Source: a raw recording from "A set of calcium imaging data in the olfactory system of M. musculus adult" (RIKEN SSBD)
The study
In vivo two-photon GCaMP imaging of the adult mouse olfactory system (sensory neuron cell bodies, their axon terminals in glomeruli, mitral/tufted cells), comparing activity during nasal airflow and during odors at several dilutions.

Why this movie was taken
It is one recording of that collection, not selected for its content. A tracheotomized mouse with GCaMP3 in mitral/tufted cells (dendrites in glomeruli, inferred) receives benzaldehyde 1:100 (inferred from the label) for 12 s, with artificial sniffing, one cycle per 0.6 s (inferred). Onset at about 55 s is inferred, not recorded. Both panels show the same 211 x 32 µm strip. Top: fluorescence, fixed contrast. Bottom: dF/F against the mean of 48-53 s, 4 µm blur: black no change, red +30%, yellow +80%, white +150% or more, blue -25%, cyan -50%. 273 frames, 0.103 s apart, each the mean of 3 scans, cover 48.0-75.9 s of an 81 s recording. No motion or bleaching correction; detector offset not subtracted.

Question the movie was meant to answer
Does fluorescence in this strip change around the odor period, and if so where, when and in which direction, and is there any rhythm at the sniff cycle?

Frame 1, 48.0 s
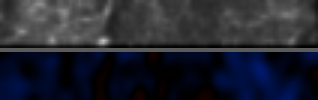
Mitral and tufted cells, the olfactory bulb's output neurons, are at rest here between odors. Each sends an apical dendrite into a glomerulus, where its tuft receives glutamate from sensory axons that share one odorant receptor. Local periglomerular and short-axon cells can inhibit those tufts, so an odor may excite some glomeruli and suppress others. GCaMP3 reports calcium entering the dendrites through synaptic receptors and voltage-gated channels, and it follows spiking with a lag of a fraction of a second.

The strip probably crosses the dendritic neuropil of several glomeruli. One end has brighter, tangled processes and a few compact bright spots, perhaps thick dendrites or small cell bodies. A dark gap, possibly a vessel or a glomerular border, separates it from dimmer, more even neuropil. Resting brightness reflects indicator expression and focus as well as calcium.

Artificial sniffing draws air through the nose about every 0.6 s. In other work, airflow alone can drive sensory neurons, so the baseline may already be rhythmic. Benzaldehyde should arrive near 55 s.

Now dF/F is near zero to slightly negative, with the deepest patches in the neuropil far from the bright tangle. This frame lies inside the reference window, so the dips could be a sniff-cycle trough, noise or slight movement; one frame cannot tell.

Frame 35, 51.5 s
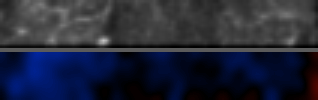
Mitral/tufted dendrites in the bright tangle already follow the artificial sniffs before any odor arrives. Their calcium signal rises and falls together about every 0.6 s, swinging some 7% above and below its mean, with six peaks between 48.2 and 51.2 s. The swing fills the tangle and stops at the dark gap. The whole tangle moves nearly in phase, as expected of dendrites that share one glomerular input.

Airflow alone probably drives this. Mitral/tufted cells in other animals fire with the airflow cycle when only clean air passes the nose, which has been attributed to mechanosensitive sensory neurons (PMC3027679). GCaMP3 smooths each cycle, so the true bursts of input may be sharper than the gentle calcium wave. Tissue movement is an unlikely source, because the bright spots show no shift at the sniff period.

The neuropil beyond the gap has little or no sniff rhythm. The far region wanders within a few percent, apart from a brief rise of nearly 10% at 50.0 s. The middle zone rises by about 6% as a whole at 50.8 s and falls back. These are probably spontaneous fluctuations. Sensitivity to airflow therefore differs between neighbouring territories, perhaps because they receive different receptor types.

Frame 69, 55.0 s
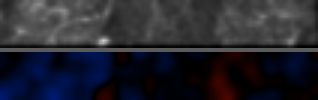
Mitral/tufted dendrites show no odor response at the nominal onset, but the tangle keeps following the airflow. Six more calcium peaks come between 51.8 and 54.9 s, again about 0.6 s apart and up to 10% above the mean, with troughs of similar depth. The tangle is therefore not held low; it swings around its mean, and 55.0 s falls on the way down from a peak.

The far neuropil fluctuates separately. It is raised by about 4% near 52.1 and 52.5 s, then drifts to about 6% below its mean by 54.6 s and returns to baseline. The dim middle zone stays within about 3%. Neither shows a clear sniff cycle, so these glomeruli are probably much less sensitive to airflow than the tangle, or their rhythm is too weak to detect. Whole-field movement would have shifted all three together.

Benzaldehyde must still reach the nose, drive sensory neurons and release glutamate onto the tufts, and GCaMP3 adds its own lag, so silence at 55.0 s says nothing yet about tuning.

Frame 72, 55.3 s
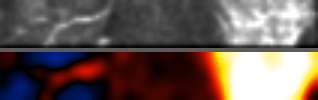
Mitral/tufted dendrites in the far neuropil now respond strongly, very probably to benzaldehyde, because the rise starts right at the inferred onset. Their calcium signal goes from baseline at 55.0 s to about +50-80% one frame later and past +150% over most of the patch by 55.3 s, where the display clips. The whole tuft field rises almost together and stops at steep borders, as expected if sensory axons sharing one receptor release glutamate throughout one glomerulus. Branches that were dim at rest now stand out around darker pockets, perhaps unlabelled axons or cell bodies.

The tangle no longer behaves as a unit: one winding process climbs to about +30% from 55.1 s, while the neuropil around it stays below its mean. It may be a dendrite of a cell with different input, though a slight focus shift could contribute. The weak rise in the middle zone may be scattered light. One rise cannot show a sniff rhythm.

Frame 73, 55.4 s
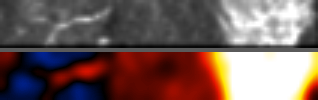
Dendrites in the dim middle zone now seem to join the benzaldehyde response, weakly and about 0.1-0.2 s behind the far glomerulus. Their signal climbs in one frame from about +6% to +13% across the whole zone, up to the dark gap. The rise is as strong beside the gap as near the active glomerulus. Scattered light should fade with distance, so my earlier suggestion of scatter now looks less likely as the main cause. More weakly driven tufts, lateral excitation or activity just out of focus could produce it; whether it lasts will show if it exceeds flicker.

The far tuft field still clips above +150%, with borders that barely move, so its input stays confined to one territory. Its fluorescence is still growing, though more slowly.

In the tangle, the winding process holds near +25%, while its surroundings lie about 6% below their mean. That level alone would not be unusual, but the airflow rhythm was due to peak at about this moment and the surroundings have not risen. One missed peak hints that the odor is already quieting the tangle.

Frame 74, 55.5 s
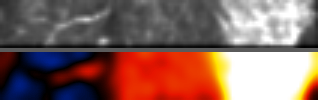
Middle-zone dendrites now clearly join the odor response: their calcium signal rises in one frame from about +13% to +34%, well beyond earlier flicker. The whole zone rises nearly evenly and stops abruptly at the dark gap, suggesting one territory with shared input, perhaps a second glomerulus whose receptor responds to benzaldehyde more weakly or later. Its main rise comes about 0.3-0.4 s after the far tufts began to brighten. The far glomerulus brightened by only a few percent over this step, which further weakens scattered light as the main cause. Lateral excitation or active neuropil just out of focus could still explain this diffuse signal.

The far tufts still clip in dF/F. Their fluorescence is still creeping up, so their response is close to its maximum but has not yet passed it. In the tangle, the winding process stays near +25%. The surrounding neuropil remains about 6% below its mean through the time when its airflow peak was due, so the gap separates tissue that the odor excites from tissue whose sniff rhythm has paused.

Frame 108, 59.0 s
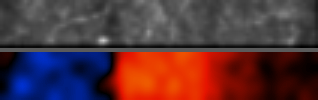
Middle-zone dendrites now respond once per sniff, while the far glomerulus fires strongly and fades. The middle calcium signal peaks at 55.7, 56.2, 56.8, 57.4, 58.0 and 58.6 s, about 0.6 s apart. The peaks climb from about +60% to +98% at 56.2 s and then decline to about +58%, with troughs 15-25% lower. Glutamate release renewed with each sniff explains this better than scattered or out-of-focus light, and indicates that the odor is still arriving.

Far tufts reach their maximum at about 55.8 s and stay clipped above +150% until 56.5 s. They then lose roughly half their signal per sniff from about 57 s, to below +10% by 59.0 s. Their input probably collapsed through sensory adaptation or GABAergic feedback; habituation of glomerular responses to long odors has been traced to the nose rather than the synapse (PMC4585128).

The winding process peaks again near 55.8-56.0 s and is back at baseline by about 57.2 s, while the far tufts still glow. Around it, the tangle sinks to about 12% below its mean by 57.5 s, and its airflow rhythm shrinks from about 7% to 1-2% either side. Both changes point to odor-evoked suppression, by local inhibition or by weaker sensory input; other studies find about a third of mitral/tufted cells suppressed by odor (cited in PMC6597857).

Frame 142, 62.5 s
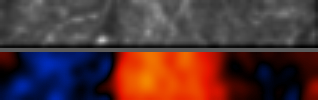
Middle-zone mitral/tufted dendrites now hold a sustained, sniff-by-sniff odor response while the far glomerulus falls silent, although benzaldehyde should still be flowing. Their calcium signal swings between about +40% and +65% every 0.6 s, with no clear decline in the peaks. Each peak probably marks glutamate released by sensory axons on that sniff, and GCaMP3's decay fills the gaps between them. Moderate drive may cause less adaptation or feedback inhibition than the strong input to the far glomerulus.

The tangle stays about 10% below its mean, with only a faint airflow rhythm of about 2% either side. It is therefore still suppressed compared with its swings before the odor. Its small peaks come nearly 0.2 s before those of the middle zone, so the two territories are driven at different phases of the same sniff. Odor transport and receptor signalling may delay the middle zone relative to a direct response to airflow.

Far tufts lose their last few percent after about 60 s, then show shallow patches about 5% below baseline. Inhibition after the response could do this, but a slow slide of the tissue by a fraction of a micrometre is under way, so the dips are not clear evidence.

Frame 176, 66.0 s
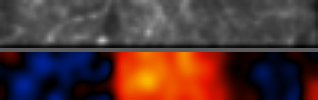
Middle-zone mitral/tufted dendrites keep responding to each sniff about 11 s after the inferred onset. Their calcium signal still swings with a 0.6 s period, between about +40% and +60%; the peaks have slipped from about +65% to +50-60%, so adaptation is slight. The strongest patches keep returning to the same places, around a compact bright spot and along a bright branch. These may be thicker dendrites with more calcium entry or less unresponsive tissue mixed in. The steady territory and rhythm fit glutamate release renewed at each sniff.

The tangle is recovering while the odor is still on. It climbs from about 10% below its mean at 62.5 s to near its mean around 65 s, and its airflow rhythm grows from about 2% to 3% either side, still less than half its size before the odor. Suppression is therefore easing, perhaps as the inhibition adapts or as sensory neurons regain their response to airflow.

Far tufts do not recover, staying near baseline with shallow 5-10% dips. Because the neighbouring glomerulus is still driven, loss of odor cannot easily explain their silence, so adaptation or feedback inhibition remains more likely.

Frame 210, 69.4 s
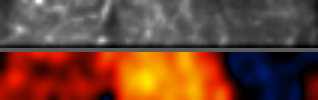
Mitral/tufted dendrites switch state around the expected end of the odor, near 67 s. The middle zone leaves its sniff-by-sniff pattern: from a trough of about +39% at 66.8 s it climbs to about +72% by 67.3 s and no longer falls back between sniffs. It stays near +60-75% with only a weak ripple, its hottest patches near +90%. The tangle does the opposite. Its airflow rhythm returns within a sniff or two and grows to about 9% either side, riding on a rising mean, with peaks of about +17% at 67.4 s and +30% by 69.2 s.

This timing, 12 s after the response began, fits odor offset. Release from odor-evoked suppression would explain the tangle's recovered rhythm and its overshoot. In the middle zone, a loss of inhibition or continued sensory firing that no longer pauses between sniffs could lift the signal; nothing here separates these.

Far tufts dip to about 5% below baseline, so this is not global excitation. Lateral position does not jump at the step, although a spot and a process by the gap sharpen, so a small focus change may add to the slower part of the rise.

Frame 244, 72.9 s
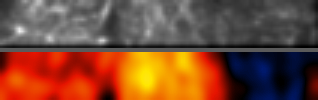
Middle-zone mitral/tufted dendrites stay active about 6 s past the expected odor end, and the tangle follows every sniff. The middle signal holds near +57-71%, without a detectable sniff rhythm. GCaMP3 clears far too quickly to carry that level from the odor period, so calcium entry must continue if the signal is neural. Lingering benzaldehyde carried in by each sniff should have kept the earlier rhythm, so prolonged sensory firing or recurrent excitation among tufts looks more likely. A brief burst of disinhibition at odor offset is insufficient alone.

The tangle swings between troughs of about +12-19% and peaks of about +30-40% every 0.6 s, a larger rhythm than before the odor. Its apparent jumps and sags are these cycles. Airflow-driven input has therefore not only recovered but overshoots, perhaps as rebound from suppression or because tonic inhibition stays low. That the middle zone beside it does not swing argues against movement as the cause.

Far tufts remain about 5% below baseline, with patches near 10%. A bright spot in the tangle fades at the strip's edge as the tissue slides slightly, so movement may affect these shallow levels.

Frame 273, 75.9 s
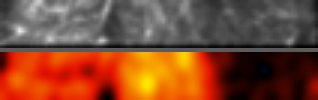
Middle-zone mitral/tufted dendrites remain active to the end of the clip, about 9 s past the expected odor end, so some drive probably persists. Their calcium signal stays near +60-73% without a sniff rhythm, easing to about +59% at 75.9 s, too late to call a decline.

The tangle keeps following the airflow, with peaks of about +30-44% and troughs of about +14-25% every 0.6 s. The low point at 74.9 s is one such trough. The middle tufts do not dip with it, so the two territories receive separate inputs.

Far tufts return from about 5% below baseline to slightly above it, with a brief rise to about +13% at 75.5 s that falls to about +4% by the end. Their bright spot sharpens meanwhile. This may be returning excitability, but slight tissue movement explains the small change about as well.

Overall, the far glomerulus responds strongly and briefly, the middle zone follows each sniff during the odor and stays up steadily afterwards, and the tangle follows airflow before the odor, is suppressed early in it, and rebounds after it.

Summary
Mitral/tufted dendrites collect glutamate from sensory axons in glomeruli, while local inhibition and sensory adaptation shape how long each response lasts. From 48 to 55 s the bright tangle followed the artificial sniffs, swinging about 7% either side of its mean every 0.60 s, while the middle and far territories only flickered. At 55.1-55.3 s, right at the inferred onset, the far territory rose past +150% behind steep borders, as expected of one strongly driven glomerulus. It peaked at about 55.8 s, had nearly returned to baseline by 59.0 s and did not recover during the odor, probably through adaptation or feedback inhibition. The middle zone followed about 0.3-0.4 s later, peaked near +98% at 56.2 s, then swung between about +40% and +65% with each sniff. Near 67 s, the expected odor end, it stepped up to about +72%, lost its rhythm and stayed near +60-70% to 75.9 s. In the tangle, one winding process rose by about 25-30% from 55.1 to 57 s. The tissue around it missed its sniff peaks, sank to about 12% below its mean by 57.5 s, recovered by about 65 s, and after 67 s swung strongly again, with peaks of +30-44%.

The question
Yes, fluorescence changes around the odor period, in both directions and differently by territory. The far territory rises strongly and briefly (55.3 s, nearly gone by 59.0 s), and the middle zone rises and stays up (59.0, 66.0 and 75.9 s). The tangle falls during the first half of the odor (57-62 s) and rises after it. There is a clear rhythm at the 0.6 s sniff cycle: in the tangle before the odor, weakly during it and strongly after it, and in the middle zone only during the odor, where it lags the tangle by about 0.17 s. The far territory has no clear rhythm. The bright spots do not shift at the sniff period, so movement does not explain it. Three repeat trials show the same sequence, including the tangle's fall and the change near 67 s, which makes benzaldehyde the very likely cause, although valve times and a blank trial are missing. The far territory's dips of 5-10% are not established as inhibition, because the tissue slides by about 0.4 µm.

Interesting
1. The odor seems to switch the tangle's airflow response off. Its sniff peak due at about 55.4 s is already missing, before its mean falls fully. Lateral inhibition from the excited glomeruli, or benzaldehyde inhibiting the tangle's own sensory neurons, could do this. I am confident of the suppression and unsure of the mechanism. Imaging sensory axon terminals, and blocking GABA receptors locally, would separate these.

2. The middle zone outlasts the odor by about 9 s and changes from a sniff-locked to a steady signal near odor offset. Lingering odor should keep the rhythm, so persistent sensory firing or recurrent excitation is more likely. I am sure of the change and unsure why. Imaging sensory axons while measuring odor concentration, and stopping the airflow just after offset, would test it.

3. The winding process rises with the far tufts (55.1 s) but is back at baseline by about 57.2 s, while they are still strongly active. It may be a dendrite of a cell belonging to another glomerulus and passing through. I am fairly sure of the timing and unsure of its identity. A z-stack or single-cell fill would trace it.

